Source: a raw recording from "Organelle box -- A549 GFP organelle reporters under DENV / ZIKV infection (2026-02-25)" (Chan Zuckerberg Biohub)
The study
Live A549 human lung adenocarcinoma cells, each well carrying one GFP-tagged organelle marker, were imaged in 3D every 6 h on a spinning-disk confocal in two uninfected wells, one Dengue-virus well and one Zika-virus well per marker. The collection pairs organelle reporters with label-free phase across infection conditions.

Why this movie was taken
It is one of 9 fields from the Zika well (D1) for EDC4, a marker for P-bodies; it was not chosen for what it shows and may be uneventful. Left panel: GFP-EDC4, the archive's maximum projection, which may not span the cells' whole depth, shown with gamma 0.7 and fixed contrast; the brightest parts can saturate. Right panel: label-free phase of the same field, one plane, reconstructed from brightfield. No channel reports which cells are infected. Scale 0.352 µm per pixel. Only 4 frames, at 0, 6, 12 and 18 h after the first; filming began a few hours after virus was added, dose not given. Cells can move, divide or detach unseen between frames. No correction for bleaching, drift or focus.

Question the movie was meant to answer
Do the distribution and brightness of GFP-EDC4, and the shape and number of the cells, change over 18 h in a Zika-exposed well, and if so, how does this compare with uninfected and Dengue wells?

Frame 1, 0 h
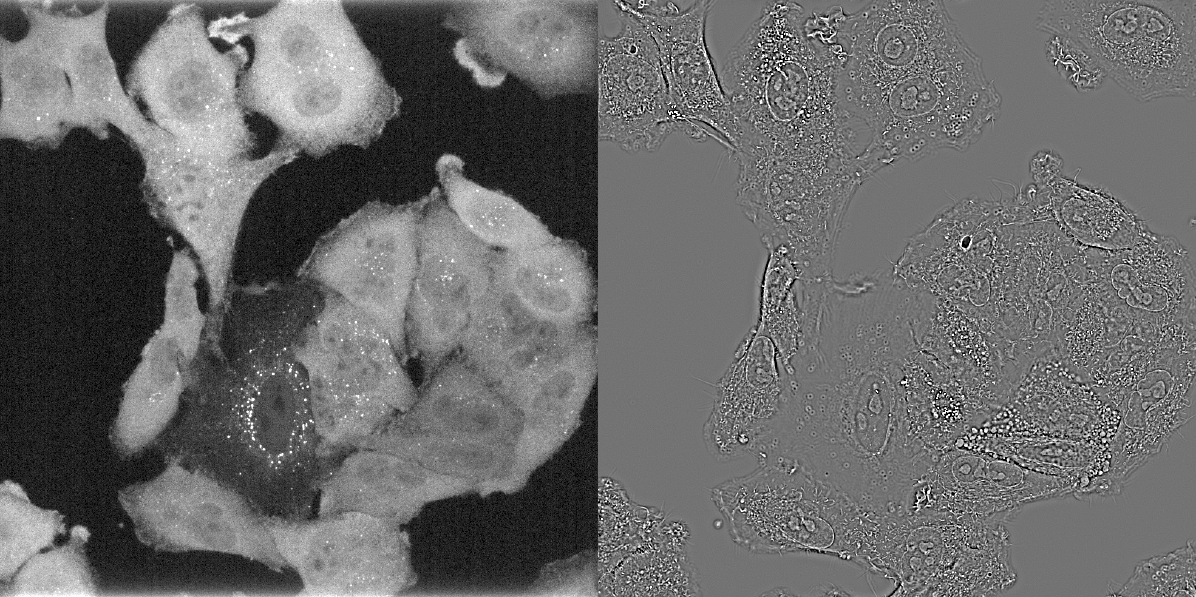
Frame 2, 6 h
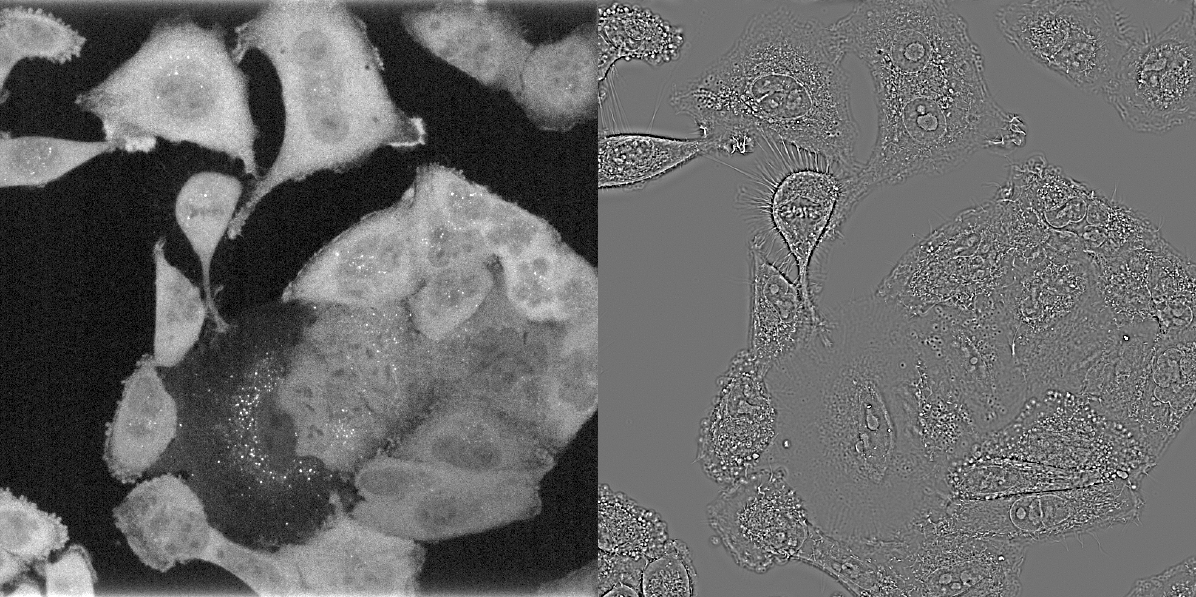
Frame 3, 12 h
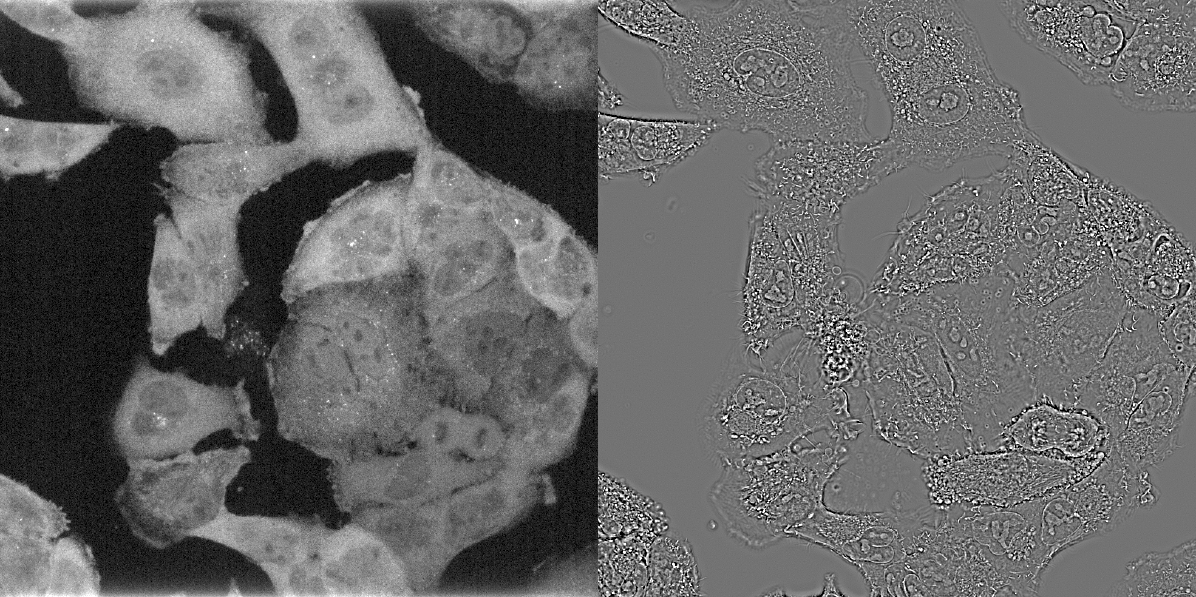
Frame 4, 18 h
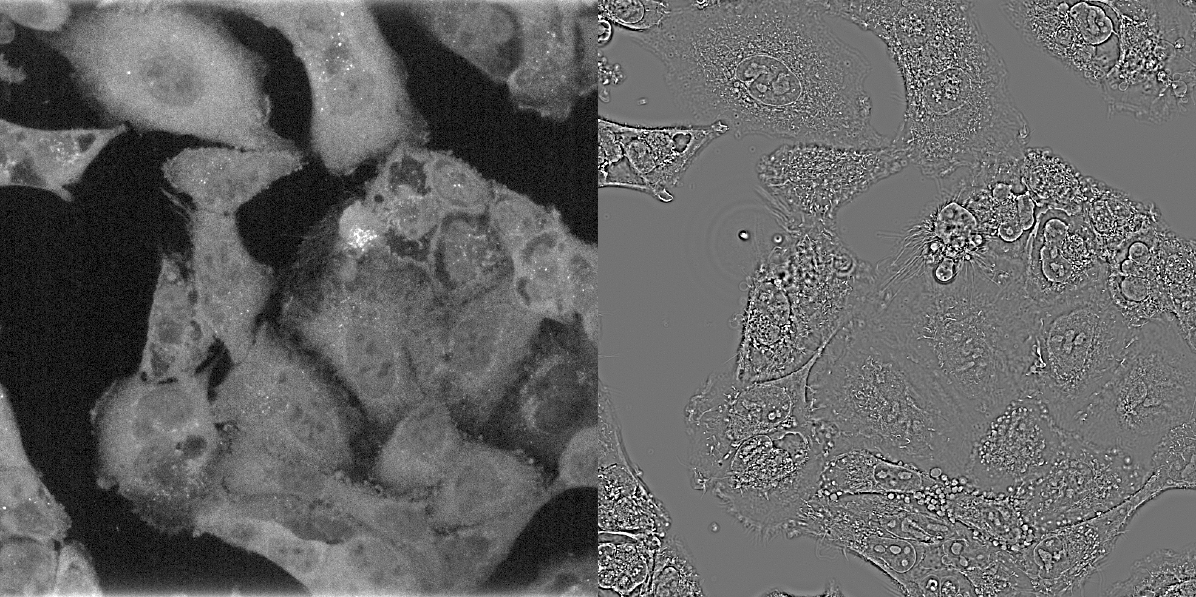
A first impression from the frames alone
Large EDC4-excluding compartments appear late and involve more cells by 18 h. Seen: smooth-walled spaces that exclude GFP-EDC4 and have matching outlines in phase are absent or inconspicuous at 0 and 6 h, present in a few cells at 12 h and in several by 18 h. Established: Zika can induce ER-derived vacuolation in other human cells (cited in the notes). Inference: this is a plausible infection effect, but swollen endolysosomes, macropinosomes or culture and imaging stress could give the same look. Nothing here marks infected cells, and one Dengue field also had one clear example.

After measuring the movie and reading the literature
Zika-well cells develop large GFP-dark spaces late
In all three fields examined from one Zika-exposed well, some cells show large clear pockets after 12 to 18 hours of filming, which were not seen in two uninfected fields and one Dengue field; whether the virus causes them was not tested.

What could not be tested comes first. No channel marks infected cells or the membrane around these spaces, all three Zika fields come from one well, and only one Dengue field was opened. The cause is therefore inferred, not shown.

What is seen: at 18 h, large GFP-dark pockets with phase boundaries were definite in 9 of 27 tiles from three Zika fields, three per field, and in 0 of 27 tiles from two uninfected fields and one Dengue field. I had already seen the fields, so this scoring was only partly blind. In the main field I found none at 0 or 6 h, few at 12 h and several at 18 h. Earlier times were judged by eye only. The other two Zika fields show the pockets late as well.

Many are not simple round vacuoles. In five of eight crops that I chose, the space is a crescent or moat beside a nucleus or around a granular body; three are irregular.

Evidence against a clean reading: an automatic dark-region count rose in every field and was not specific. With strong phase texture required it gave 40, 33 and 56 in Zika, 7 and 19 in uninfected, and 28 in Dengue. One pocket was hardly darker than nearby cytoplasm, 0.229 against 0.242. Zika field 8 has a crescent-shaped gap beside a raised cell already at 6 h. Some late moats could likewise lie between cells.

Could the data handling produce it? A maximum projection hides small vacuoles more readily than it creates dark ones, because cytoplasm above or below fills them in. But a projection that misses part of the cell's depth could leave a region dark, and it cannot tell an enclosed pocket from a gap between cells. Phase is one plane, so an outline may come and go with focus. Agreement of the two channels makes a pure artefact unlikely. Frames 6 h apart do not show how a pocket forms.

Zika-induced vacuolation, perhaps of the ER, is the best explanation (about 65%). It is already known in other human cells: the nearest paper I opened is a review, with supporting data in myoblasts and neural progenitors. A549 cells raise unfolded-protein-response transcripts after Zika. Swollen endolysosomes, extracellular spaces and a well effect remain. Only the nucleus-hugging shape in live A549 might be new, after a limited search.

The tests needed are blind cell counts in all EDC4 fields, the archive's NCLN (ER) wells at matched times, more wells, and viral antigen staining.

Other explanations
Likelihoods overlap because more than one kind of space may be pooled. 1. Swollen endolysosomes or macropinosomes, about 20%: for, clear contents and a grape-like cluster in field 8 (tile 48); against, crescents moulded on nuclei. Not excluded. 2. Extracellular space (retracting or overlapping cells, cell-in-cell), about 20% for a substantial share: for, moats round whole granular bodies, polygonal spaces in field 3, the 6 h gap in field 8; against, the pocket inside the left-edge cell and small pockets enclosed by cytoplasm. 3. Well-specific stress, light or culture effect, about 20%: for, one Zika well; against, both uninfected wells lack clear pockets. Crowding does not explain it simply: cell-covered fraction at 18 h was 0.72, 0.82, 0.65 in Zika, 0.72 and 0.89 in uninfected, 0.65 in Dengue. 4. Projection, focus or display artefact as the whole cause, under 5%: see the full report. 5. Ordinary look-alikes (thin lamellae, nucleoli, cell gaps): present in all conditions; they dominated the automatic count and could account for some 'probable' tiles.

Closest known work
Nearest opened: PMC6971992 (review, passages opened). Same: it summarises ER-derived cytoplasmic vacuoles in Zika-infected cells, seen by time-lapse and electron microscopy, leading to paraptosis-like death. Differs: infection established there; not this A549 reporter dataset. The primary paper, Monel et al. 2017 EMBO J (PMC5470047), was attempted and could not be opened. PMC7508361 (opened): strong vacuolation in Zika-infected human myoblasts by EM at 48 h; different cell and time. PMC9555206 (opened): 217 of 247 infected neural progenitors vacuole-positive; different cell. PMC13288479 (passages opened): Zika in A549, unfolded-protein-response transcripts up by 16 h, about 80% of infected cells with asymmetric replication clusters by 24 h, microtubule cage round cluster and nucleus; the passages read do not describe clear moats. PMC9431523 (opened): Zika damage in A549 by impedance; returned passages do not describe vacuoles. PMC10754076 (opened): perinuclear flavivirus ER compartments; no match for vacuole, swelling, crescent or A549. PMC7697661 (abstract only): vacuoles in infected neural progenitors. Left as possibly new: only the crescent shape beside nuclei in live A549, in 5 of 8 chosen crops, and that rests on a limited search.

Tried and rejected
Automatic counting of GFP-dark regions: marks gaps, lamellae and nucleoli in every field, rises in every field from 0 to 18 h, and is not a validated vacuole count. It leans the same way as the tiles but Dengue (28 strong-phase regions) nearly reaches Zika field 8 (33). Dark patches in the thin lamella of a large cell in field 8 are present from early frames without phase walls: not counted. The bright cluster at 18 h in the main field coincides with a blebbing, probably dying cell: not counted as a pocket. My earlier statement that both uninfected fields end denser was wrong: one equals the main field and one is denser.

